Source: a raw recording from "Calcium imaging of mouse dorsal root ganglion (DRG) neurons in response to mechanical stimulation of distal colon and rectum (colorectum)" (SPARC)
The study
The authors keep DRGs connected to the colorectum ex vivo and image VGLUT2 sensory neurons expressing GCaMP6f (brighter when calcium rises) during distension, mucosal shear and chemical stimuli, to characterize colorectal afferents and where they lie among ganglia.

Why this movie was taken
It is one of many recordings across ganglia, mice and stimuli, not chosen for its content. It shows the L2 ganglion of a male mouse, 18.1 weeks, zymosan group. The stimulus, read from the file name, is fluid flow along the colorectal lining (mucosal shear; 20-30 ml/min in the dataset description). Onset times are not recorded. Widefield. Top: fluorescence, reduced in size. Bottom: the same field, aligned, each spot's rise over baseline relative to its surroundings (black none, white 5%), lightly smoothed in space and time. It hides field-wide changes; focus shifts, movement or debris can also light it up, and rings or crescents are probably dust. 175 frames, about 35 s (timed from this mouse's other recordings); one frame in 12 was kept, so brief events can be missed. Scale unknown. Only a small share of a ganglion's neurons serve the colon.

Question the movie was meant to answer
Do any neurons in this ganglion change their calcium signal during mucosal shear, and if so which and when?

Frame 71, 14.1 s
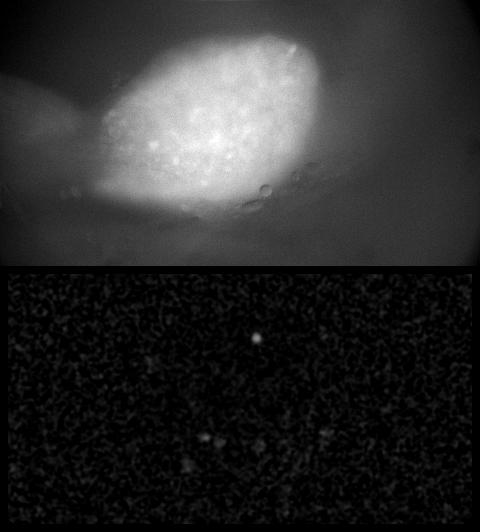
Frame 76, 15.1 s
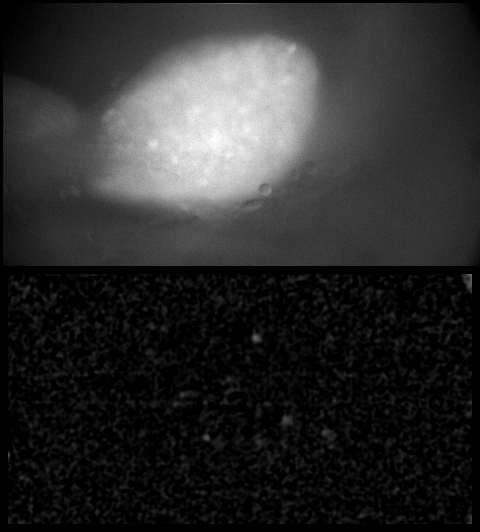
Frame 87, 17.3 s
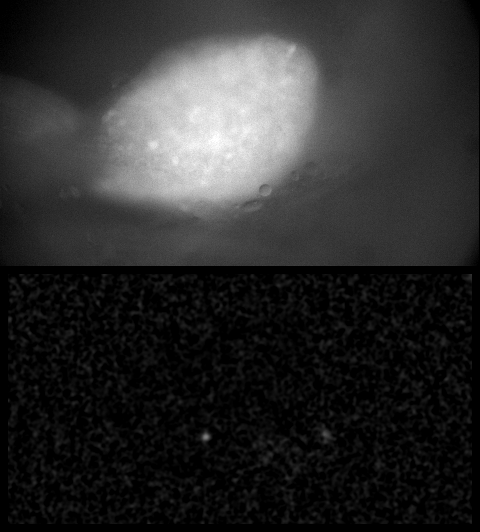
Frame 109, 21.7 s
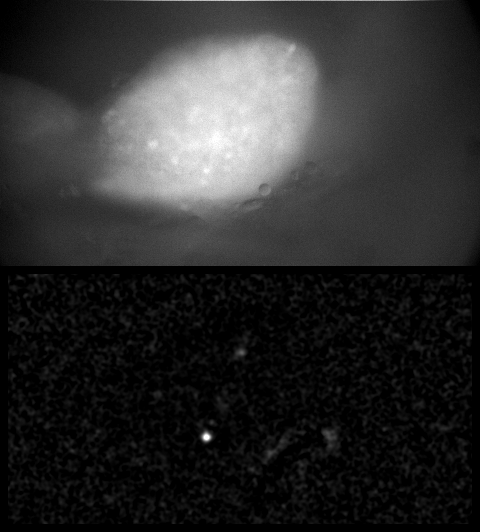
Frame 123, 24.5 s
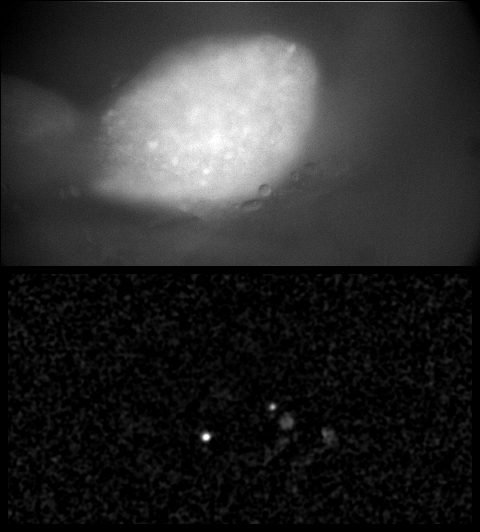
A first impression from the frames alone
A modest rise that nearly clears, then about twelve seconds of sustained calcium. Frames: this neuron rises weakly at about 13.5-14.9 s and returns to background by about 16.5 s. It climbs again from 16.9 s, stays near the display ceiling until about 29 s, then declines over roughly four seconds. No other compact cell here stays raised so long. Established: a GCaMP6f plateau lasting this long normally needs continued calcium entry. Inference: this could be a slowly adapting afferent that keeps firing during flow, with the first rise as a sub-maximal response. It could also be a spontaneously bursting cell sensitized by zymosan, or a calcium-store or sodium-calcium exchanger plateau that outlasts the spikes. The steady level could reflect a constant firing rate or a clipped display.

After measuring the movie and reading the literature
Long neuron glow, also seen without visible stimulus
One small sensory nerve cell stayed bright for about 13 seconds while fluid was probably flowing through the gut, but it did so in only one of two flow recordings and was already just as bright before any visible stimulus in another recording, so a cell that is active by itself is more likely than a flow sensor, though this is not proven.

Is this small L2 neuron a slowly adapting flow sensor? Valve times and a no-flow recording are missing, so the decisive tests cannot be run. What follows is a lean, not proof.

The event is real. The cell rises 2.4% at about 13.5-15 s, returns to within noise by 16.5 s, climbs from 16.9 s to 8.3% and stays above half maximum for 13.7 s, sagging to 6.8% before it declines from 29.5 s. None of 263 random positions comes near it. Bump and plateau have one centre and width; constantly bright spots barely change. A few pixels reach the 8-bit ceiling, but the unclipped rim has the same shape. Keeping one frame in twelve, shrinking and aligning the data cannot create a 13 s change confined to one soma; sparse sampling can hide spikes and make the plateau look smoother than it is.

Tissue jitter rises abruptly at 12.4 s, which I infer is flow onset. This cell follows within 1-1.5 s. Of 8 cells with a callable onset, it is the only one to start within 2 s after the jitter; 3 were active earlier and 4 began more than 13 s later. One match chosen afterwards is weak evidence, and the cell pauses and later declines while jitter continues.

Across this ganglion's recordings the cell was active in 1 of 2 shear movies. In the repeat it stays flat at 3.1-3.4%, in a plane where a lit cell would have been visible. In distension movie Lyr1_3d it is already at the same height, 15%, from frame 1, about 6 s before visible distension. Its onset there was not recorded, so an after-effect of an earlier stimulus is possible, and its later fade is partly a focus change. Other points against my reading: a smaller bump in Lyr1_2d ends with a distension step, and another cell in the repeat shear movie has a 13 s plateau beginning close to, though apparently before, movement onset.

I favour ongoing, stimulus-independent activity (about 65%), with a true shear response at about 20%. Firing above 0.5 Hz is known to sum into a raised GCaMP6f level in this preparation, so steady firing would suffice; firing, stores and exchanger were not tested. Nor was zymosan: one saline movie also contains a 9 s event.

The nearest opened paper, PMC11017743, already reports spontaneous calcium activity in DRG neurons that increases with inflammation. What remains is one colorectum-attached L2 neuron with an unusually long plateau. It shows how a single shear trial could mislabel an ongoing-active cell as a mucosal afferent.

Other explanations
1. Slowly adapting shear-sensitive afferent (about 20%): for, onset 1-1.5 s after jitter onset; against, 1 of 2 shear movies, equal plateau without visible stimulus, gap at 16-17 s and decline from 29.5 s while jitter continues. Fatigue or unsteady flow would rescue it.
2. After-discharge or slow calcium clearance following an earlier unseen stimulus (about 10%): explains the lit state at frame 1 of Lyr1_3d; inter-trial times unknown. Decline over about 4 s here is slower than the 1.3 s single-spike transient.
3. Distension-sensitive cell (about 4%): in Lyr1_2d its amplitude goes 1.9 to 6.8 and drops as the second step is released at about 17 s, while static spots change by 15% or less, so the bump is mostly real. No response to larger steps; in Lyr0_2d only a drift from 0.3 to 2, where static spots drift too.
4. Focus, motion, bleed-through or clipping (about 1%): contradicted by checks.
Zymosan sensitisation as cause: cannot be tested; one saline movie also starts with a 9 s event.

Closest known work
PMC11017743 (opened), nearest for the favoured reading: spontaneous calcium activity in mouse L4 DRG neurons, 31.5% after CFA and 10.2% in controls, 91.9% blocked by nerve lidocaine. Same: activity in DRG somata without stimulus. Differs: GCaMP6s in vivo, paw inflammation, action-potential origin tested there and not here. Left as new: one colorectum-attached L2 neuron with a 13 s plateau.
PMC6513768 (opened): GCaMP6f recording of colorectal afferents with shear and distension; transients summate above 0.5 Hz, enough to give such a plateau. Differs: L5-S1, evoked responses only.
PMC7991386 (opened): same preparation including L2; as above.
PMC4118315 (abstract only): store-operated calcium entry in nociceptors; possible mechanism, untested here.

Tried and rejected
Clipping as source of the flat top. Focus or shift. Contamination by the dimming lower soma (far-side background removed a false 0.8% offset seen). Random-position and static-spot nulls. Mismatched cell across movies. Spike steps on the plateau (not informative at 5 frames/s). Automated spot lists of the distension movies include movement edges, so they were not used for rates. The onset census screened 13 spots; 5 gave no callable onset, including the bright cell at (141,274), which rises at about 24 s by eye.

